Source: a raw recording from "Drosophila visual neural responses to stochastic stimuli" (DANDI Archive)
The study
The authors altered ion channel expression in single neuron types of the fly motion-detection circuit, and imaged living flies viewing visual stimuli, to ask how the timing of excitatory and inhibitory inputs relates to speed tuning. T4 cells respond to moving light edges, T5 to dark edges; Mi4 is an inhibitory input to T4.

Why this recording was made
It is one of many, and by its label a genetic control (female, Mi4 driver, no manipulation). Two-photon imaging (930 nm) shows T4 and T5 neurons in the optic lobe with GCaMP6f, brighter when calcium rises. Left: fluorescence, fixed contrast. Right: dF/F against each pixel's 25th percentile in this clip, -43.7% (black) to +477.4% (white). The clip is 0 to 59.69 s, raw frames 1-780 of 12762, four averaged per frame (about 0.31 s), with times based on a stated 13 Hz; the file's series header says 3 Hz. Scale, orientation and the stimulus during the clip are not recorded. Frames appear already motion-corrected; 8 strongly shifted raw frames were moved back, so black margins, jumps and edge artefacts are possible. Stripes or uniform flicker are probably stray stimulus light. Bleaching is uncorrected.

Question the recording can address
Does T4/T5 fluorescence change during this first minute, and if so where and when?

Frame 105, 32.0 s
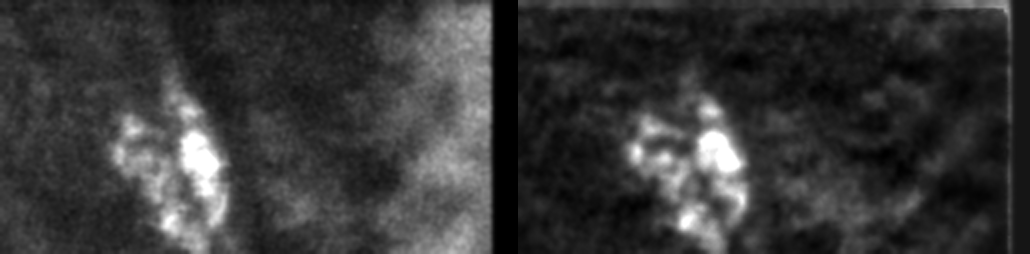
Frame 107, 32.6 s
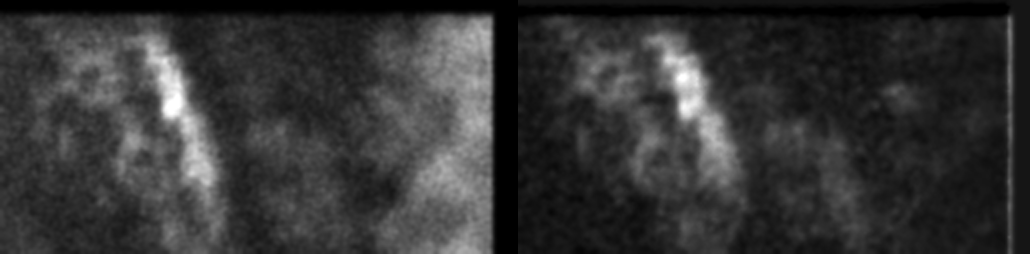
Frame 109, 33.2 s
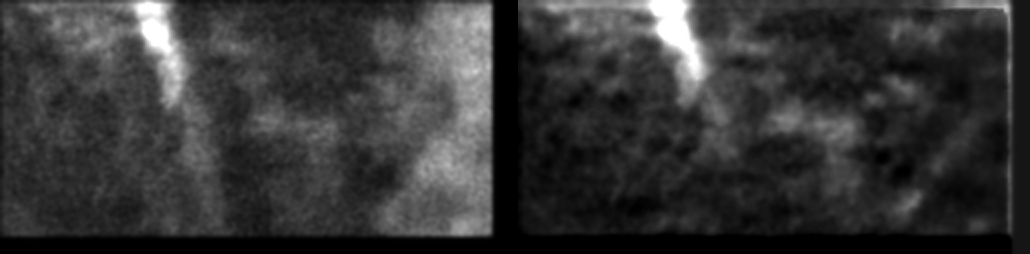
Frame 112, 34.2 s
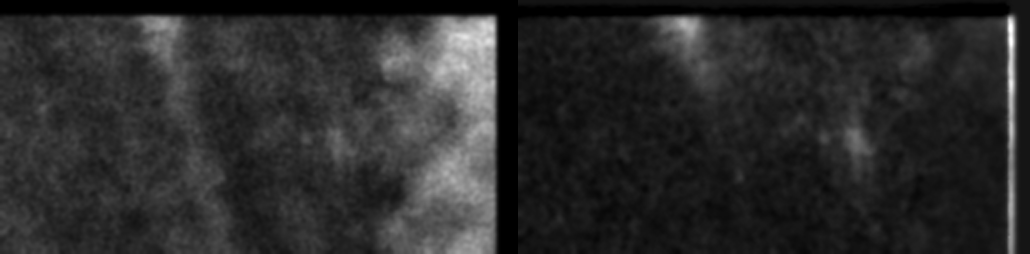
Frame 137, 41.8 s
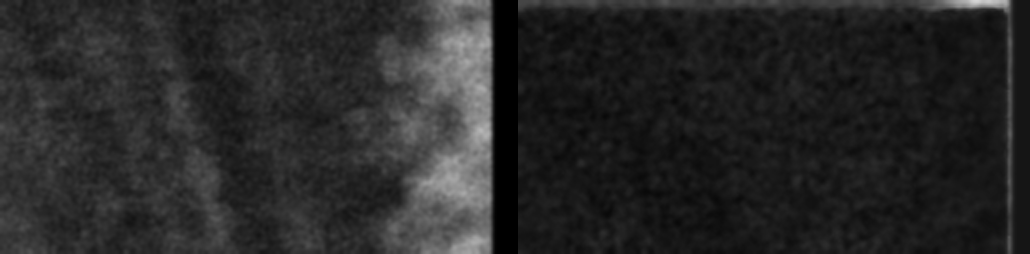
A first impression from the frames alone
Two waves in the same direction along the same band differ in speed, onset and texture. Frames: at 32.0 s about half the visible band is already intense and nearly continuous, and the peak reaches the far border by 33.2 s. At 44.0 s only a compact cluster fires, and the wave then advances as discrete puncta and an arch until about 46.2 s, roughly twice as long. The first two waves also light different puncta in a shared strip (comb and loop versus branches and fingers). Inference: a faster edge could explain speed and onset. Different puncta could also mean that light and dark edges recruit separate T4 and T5 terminals in one layer. The weaker alternative is a change in focus, since the field shifts around 31.7-32.0 s.

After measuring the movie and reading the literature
Light and dark edges light different nerve endings
Two waves of activity run the same way along a band in the fly's motion centre at nearly the same speed, but they light up different sets of spots, probably because a light edge drove one (T4 cells) and a dark edge the other (T5 cells).

The first reader saw two calcium waves travelling the same way along an oblique T4/T5 band and thought they differed in speed, onset and texture. The speed claim fails, the onset claim is partly right, the texture claim holds. What cannot be tested comes first: the stimulus is not stored and T4 and T5 carry the same label, so edge polarity and cell type are inferred.

Speed: after correcting field shifts, the waves cross the visible band in 1.68 and 1.81 s in the right strip and 1.33 and 1.30 s in the left. Right-strip half-rise times are somewhat shorter in wave 3 (1.27 against 1.69 s, overlapping intervals). The stills misled because wave 3 starts abruptly: its lower half rises in about one 0.31 s frame, against about two in wave 4. Four of four strips in two flies lean this way, but the intervals separate in one. The cause is untested.

Texture: each wave's fine map is reproducible within itself, yet waves 3 and 4 show essentially no match. Stray screen light suggests why. In six of six movies the dim background rises, falls, rises and falls on one schedule, placing waves 1 and 3 in light-edge and 2 and 4 in dark-edge epochs. If polarity chooses the terminals, waves 1 and 3 should match, and 2 and 4, although they run in opposite directions. In the control with the same view, 581, four of four same-polarity pairs match (0.44-0.82) and eight of eight cross pairs do not at zero shift. In the main movie the effect is weak, just above shifted controls in two of two strips (0.21, 0.18), and its right-strip light-light match is absent without a shift. Across whole fields, the polarity statistic passes in five of six movies, same-polarity pairs in six of twelve and cross pairs in three of twenty-four. Movie 250 fails; in 099, same-direction maps match instead. I therefore claim the pairing for 581 and, weakly, this movie.

Focus is a poor main rival. The field jumps during wave 3, but waves 1 and 4 share a stable state and still differ, and left-strip waves 1 and 3 match across states. Averaging and clipping affect onset and smoothness, not which spots light. Each wave is a single event.

The likely biology is ordinary: T4 and T5 endings intermingle in shared layers and answer light and dark edges respectively. Published work already sorts lobula plate pixels this way (PMC8769539; PMC13211874). The source paper could not be opened. Nothing biological is left as new.

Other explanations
1) Faster edge in wave 3: against - whole-band centroid times and upper-half slopes match; for - quick start and shorter right-strip half-rise. About 5%. The quick start may reflect receptive fields at the screen border when the edge or an epoch luminance step appears (untested).
2) Focus or lateral shift as main cause of different maps: for - field displaced at frames 104, 105, 109, static match 0.92 in w3 against 0.985 in w1 and w4. Against - w1 and w4 share that state and still do not match (-0.10, -0.01); left w1 and w3 match across states, the same with displaced or undisplaced frames (0.29, 0.29); 581 shows the effect clearly. About 10%; probably dilutes the match here.
3) Trial-to-trial variety with identical stimulus: against - same-polarity waves reproduce up to 0.82 in 581. About 3%.
4) Directional subtype rather than polarity: for - 099. Against - in 581 maps agree across opposite travel and disagree within one direction. About 7%.
5) Clipping and averaging: contribute to the continuous look only. Not exclusive of the others.
Processing: each frame averages 4 raw frames (0.31 s), which limits the onset claim to about one to two frames and could blur but not create polarity-paired maps. The clip is 780 of 12762 raw frames, so each wave is one event: no repeats of an identical edge are available. dF/F against the clip's 25th percentile is shared by all waves and cannot make only same-polarity maps agree.

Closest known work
Nearest: PMC8769539 (opened): T4/T5 axon terminals imaged with GCaMP6f in the lobula plate during ON and OFF moving edges; pixels grouped by contrast preference and layer, with a contrast-selectivity threshold for 'clean T4 or T5 responses'. Same: light- and dark-preferring pixels separate within a layer. Differs: there a method of cell extraction, here a map correlation between single waves. Left as new: nothing biological, only this check on unlabelled raw clips.
PMC13211874 (opened): same contrast-index separation of T4 and T5 pixels.
PMC8371135 (opened): passages seen concern Tm9/CT1 inputs to T5; not a direct match.
PMC5737883 (opened): GCaMP6m T4/T5c imaging; did not identify terminals, averaged medulla and lobula separately.
PMC5047565 (opened): lobula plate T4/T5 terminals; passages seen do not split light from dark.
PMC5582866 (abstract only): T4 ON, T5 OFF, four subtypes each.

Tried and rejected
Unregistered row signals (replaced by registration on static tissue at right). Best-shift correlations alone, because some matches sat at the search border; zero-shift values and shift nulls used. Response timing across flies: only 581 correlated well (0.64 at lag 0; others 0.18-0.28 at best). Texture index did not separate the waves. Field-wide maps in 250 and 099: 250 uninformative (half agreement 0.18-0.35), 099 contrary for same-polarity pairs. Field-wide maps in 396 and 912 may include dendrites, where T4 and T5 lie apart anyway, so they support polarity but not shared strips.

